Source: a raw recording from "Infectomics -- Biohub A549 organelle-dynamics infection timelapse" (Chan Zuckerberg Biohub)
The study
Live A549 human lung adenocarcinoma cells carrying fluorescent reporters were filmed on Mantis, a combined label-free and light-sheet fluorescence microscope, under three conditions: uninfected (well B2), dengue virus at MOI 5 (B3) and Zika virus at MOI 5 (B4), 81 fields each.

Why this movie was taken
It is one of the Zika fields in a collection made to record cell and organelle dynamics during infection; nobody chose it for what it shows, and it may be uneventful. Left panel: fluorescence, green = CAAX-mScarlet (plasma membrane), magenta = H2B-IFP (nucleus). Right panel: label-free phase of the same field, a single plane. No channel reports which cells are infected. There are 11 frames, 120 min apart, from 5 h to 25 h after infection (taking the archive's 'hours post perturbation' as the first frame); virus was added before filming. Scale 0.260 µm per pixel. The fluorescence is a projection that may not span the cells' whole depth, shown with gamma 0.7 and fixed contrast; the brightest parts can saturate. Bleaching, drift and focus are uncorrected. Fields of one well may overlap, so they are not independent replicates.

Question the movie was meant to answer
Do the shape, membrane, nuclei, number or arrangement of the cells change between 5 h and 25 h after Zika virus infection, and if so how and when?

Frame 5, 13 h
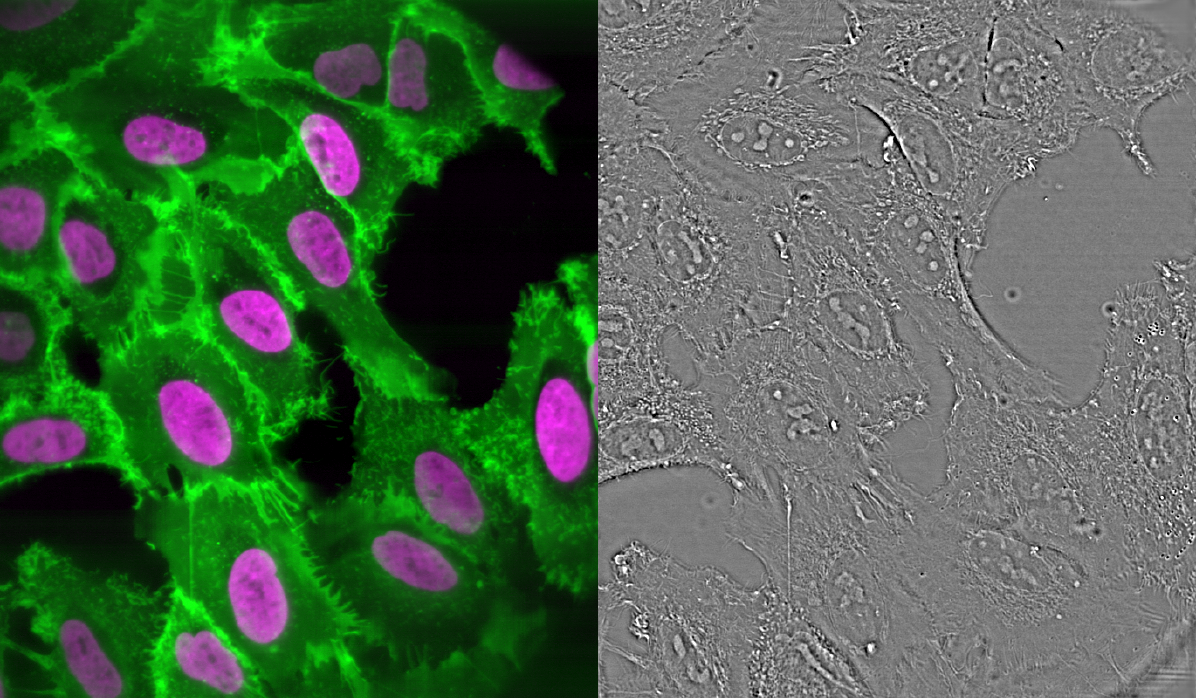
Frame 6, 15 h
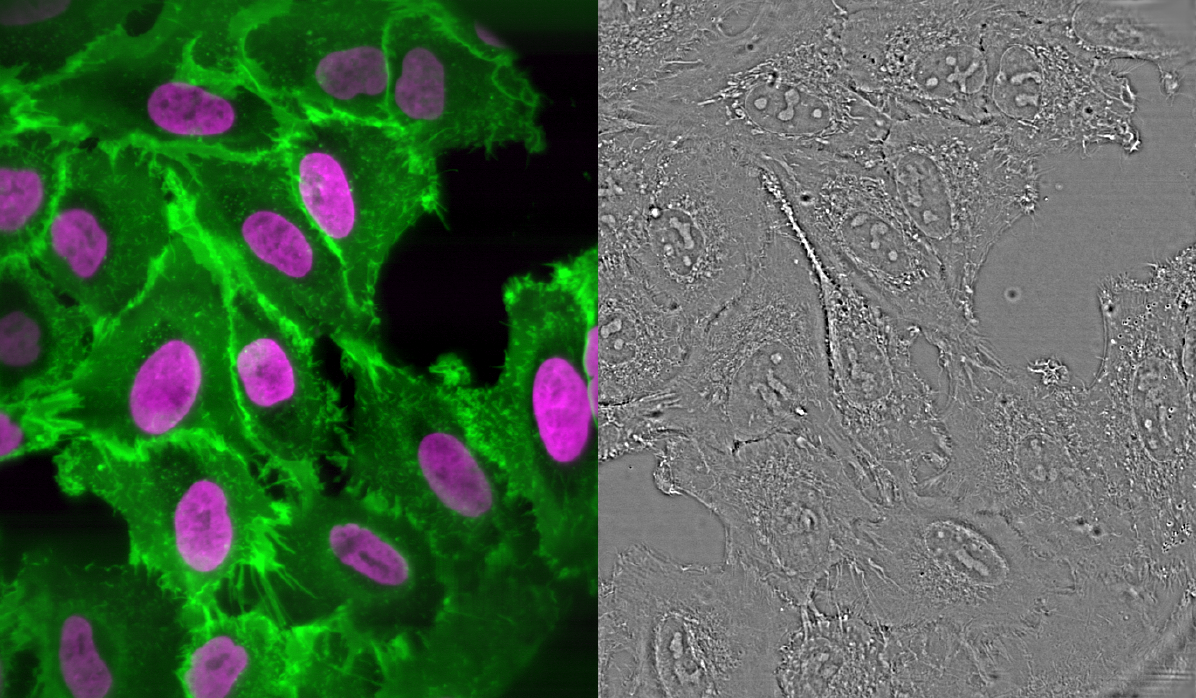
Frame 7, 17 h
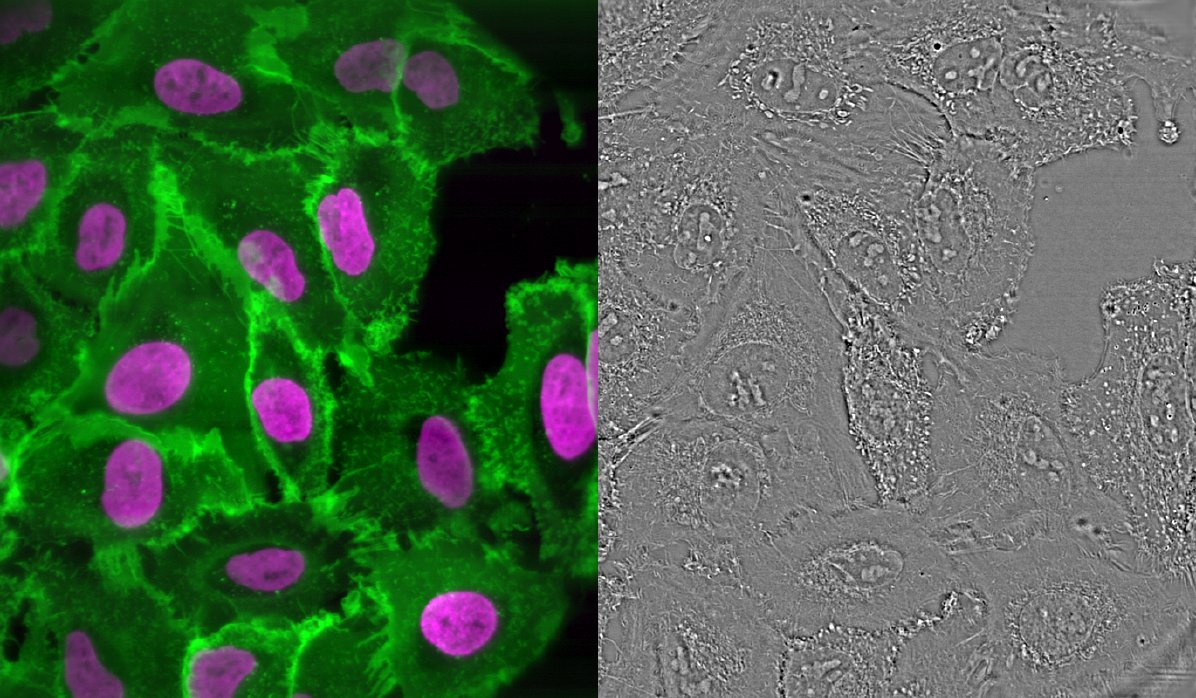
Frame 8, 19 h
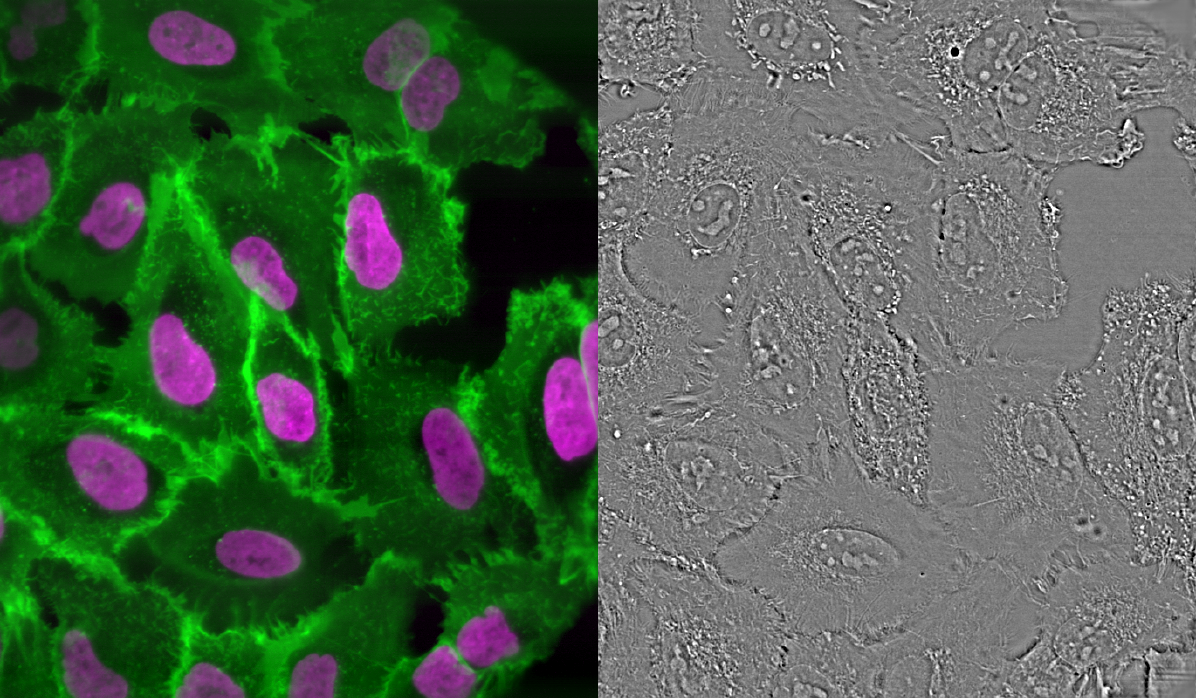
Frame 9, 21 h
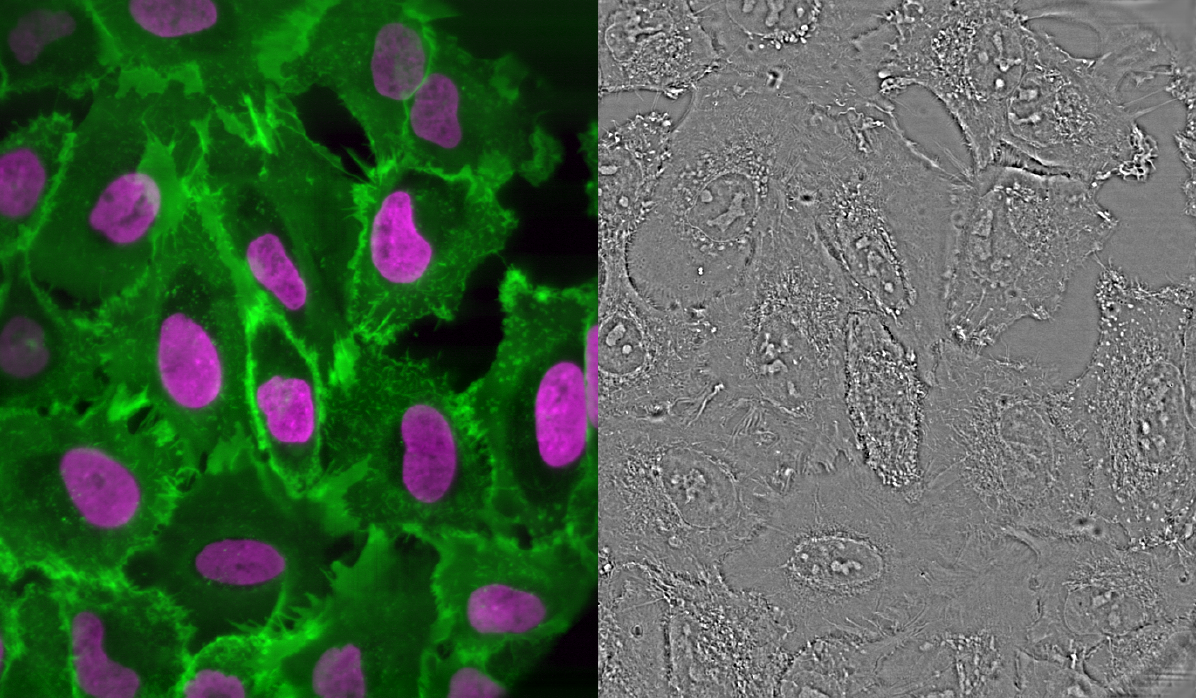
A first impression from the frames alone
Nuclei in one patch shift from smooth ovals at 13 h to mostly notched or lobed by 23-25 h. Seen: at 13 h the central nuclei are nearly all convex. From 17 h the gap cell and the diamond's upper neighbour show notches. By 23-25 h the diamond nucleus, its upper neighbour, the gap cell and both likely daughters are indented or lobed, while the broad-nucleus cell stays smooth. The notes treat each deformation as separate and reversible, but together they look like a late local accumulation. Known: flaviviruses build juxtanuclear ER replication sites and rearrange the cytoskeleton around them, which can press on the nucleus. Inference: infection is one possible cause; crowding, recent division and cell overlap are others. The summary reports notched nuclei in uninfected fields too, so only a time-resolved rise relative to those controls would matter.

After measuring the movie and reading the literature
Some nuclei become notched late; controls do too
In one Zika-exposed field three followed nuclei went from smooth to dented between 13 and 25 h and two more dented nuclei probably came from a division, but virus-free cells show similar dents and nothing in the movie tells which cells were infected.

Infection could not be tested: no channel marks infected cells, and density and division age were not matched. What follows concerns shape.

The first reader saw something real. Three of three named nuclei (diamond, upper neighbour, gap cell) went from convex at 13 h to indented at 25 h, with solidity falling from about 0.98 to 0.944, 0.908 and 0.950 at three thresholds. Two of two likely daughters are lobed, and the broad nucleus stays smooth. A tilted or folded nucleus could look notched in projection, which I cannot exclude.

The trend in the field is partly a matter of baseline. Notched fractions were 12/29 at 5-9 h, 2/37 at 11-15 h and 14/36 at 21-25 h, with the earliest frames bright or saturated. The upper nucleus and the daughters' mother had earlier notches. The diamond and gap nuclei did not: both were smooth from 5 to 15 h, so their change is new within the movie.

The five nuclei have different histories. Two probably follow a division between 21 and 23 h, each with roughly half the mother's area and H2B signal; an uninfected field shows similar irregular pairs. Two lie in cells that look narrower with bright phase edges, resembling published wrinkling on rounding and crowding, but nuclear area fell 35% in one and only 5% in the other. One, the gap nucleus, has neither history and a single broad concavity.

Controls leave infection open. A clear rise occurred in 1 of 3 uninfected fields (4/33 to 18/57), and pooled uninfected fields were nearly flat (25/105 to 35/130). Late fractions were 31/79 in Zika and 35/130 in uninfected fields (nominal p = 0.07, repeated cells, one well each). The main field rose most of six, but was selected. Tracked smooth nuclei became notched in 3/6 here, 1/4 in other Zika and 2/11 in uninfected fields. Against a viral effect, 4-h conversions were 2/37 here and 10/110 uninfected.

If the gap cell is infected, the reading is in print: nuclei become bean-shaped beside the Zika viroplasm, mature in 79% of infected cells at 24 h against 23% at 12 h (PMC8699624). Vimentin-dependent dysmorphia occurs in A549 without virus (PMC11647624). The record has no paper.

I conclude that the dents are seen and their cause is not. Coinciding ordinary processes are somewhat more likely than a viral cause for the patch (about 55%); a known viral dent remains plausible for the gap nucleus. Staining for viral antigen and replication sites at the end of filming, with each nucleus traced to its last division and density-matched controls, would decide.

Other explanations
(a) Zika replication compartment denting the nucleus: about 30% likely for at least one named nucleus, best for the gap cell; about 10% for the whole patch. For: PMC8699624 reports bean-like nuclei beside the viroplasm with matching timing; the gap cell has one broad concavity, stays smooth to 15 h, has no division in view, and has granular phase material on that side at 21 h. Against: 1 of 5 nuclei has that shape; granules also surround other nuclei; no infection marker; notches also occur uninfected. 
(b) Infection-driven compaction or early death of the diamond and upper cells: about 15%, not exclusive of others; their fate is beyond the last frame. 
(c) Vimentin or other cytoskeletal pressing without virus: reported in TGF-beta-treated A549; untested here. 
(d) Crowding or overlying neighbours: plausible, unmatched for density; overlap alone does not make the outline, since H2B itself is indented. 
(e) Segmentation, bleaching or focus: less than 5% for the named dents, visible by eye and at three thresholds, but it does affect field fractions. 
(f) Projection: a tilted, folded or rotated nucleus could look notched or smaller in a two-dimensional projection that may not span the cell. This cannot be excluded for any single nucleus, least the upper at 25 h, whose area fell by 35%.

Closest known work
PMC8699624 (opened, passages), the nearest: in Zika-infected cells the nucleus is typically distorted into a concave bean-like shape beside the viroplasm; mature structure in 79% of infected cells at 24 h against 23% at 12 h. Same: virus, timing and, for the gap cell, shape. Differs: viral and ER markers there, none here; most nuclei here are multilobed. Left as new: at most a live 2-h-interval view of one nucleus denting, without proof of infection.
PMC13288479 (opened, passages): Zika vesicles cluster on one side of the nucleus in A549, with a vimentin cage; passages read do not address nuclear shape. 
PMC10754076 (opened, passages): live Zika ER compartments converge near the nucleus; passages read do not report indentation. 
PMC13517270 (opened, passages): toroidal compartment beside the nucleus. 
PMC10766649 (opened, passages): SUN2 in flavivirus cytoskeletal rearrangement; passages read do not address shape. 
PMC13650492 (opened, passages): nuclear wrinkles rise with density and cell rounding and reverse on spreading; lamin wrinkles in other lines, no virus. 
PMC11647624 (opened, passages): vimentin at nuclear concavities in MDA-MB-231 and vimentin-dependent dysmorphia in TGF-beta-treated A549. 
PMC13761373 (opened, passages): blebs typically form within 12 h after mitosis in mouse fibroblasts; blebs, not notches. 
PMC7381349 (opened for word search): no match for nuclear-shape words.

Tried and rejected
Not run or not runnable: infection marker (none); dengue field (not opened); matching for density (object counts only, a check: main 15-20, uninfected 9-14, 10-25 and 24-27 per frame); time since division for all nuclei; cell area or height of the diamond and upper cells; three-dimensional shape.
A field-wide Zika-specific rise: not established; other fields move with threshold. Automatic tracking kept only 4-8 nuclei per field. Tracked smooth nuclei that became notched: main 3/6, other Zika 1/4 (its last frame is a doubtful segment, 0.767), uninfected 2/11 (one had returned to 0.966 at 25 h). Notched-to-smooth within 4 h: main 1/7, other Zika 11/24, uninfected 15/57, so recovery was not more frequent in uninfected fields. Rim nucleoli give false depth (upper-left nucleus). My first statement that the accumulation is largely a choice of baseline was too wide: it fits the field fraction and the upper nucleus, not the diamond or gap.

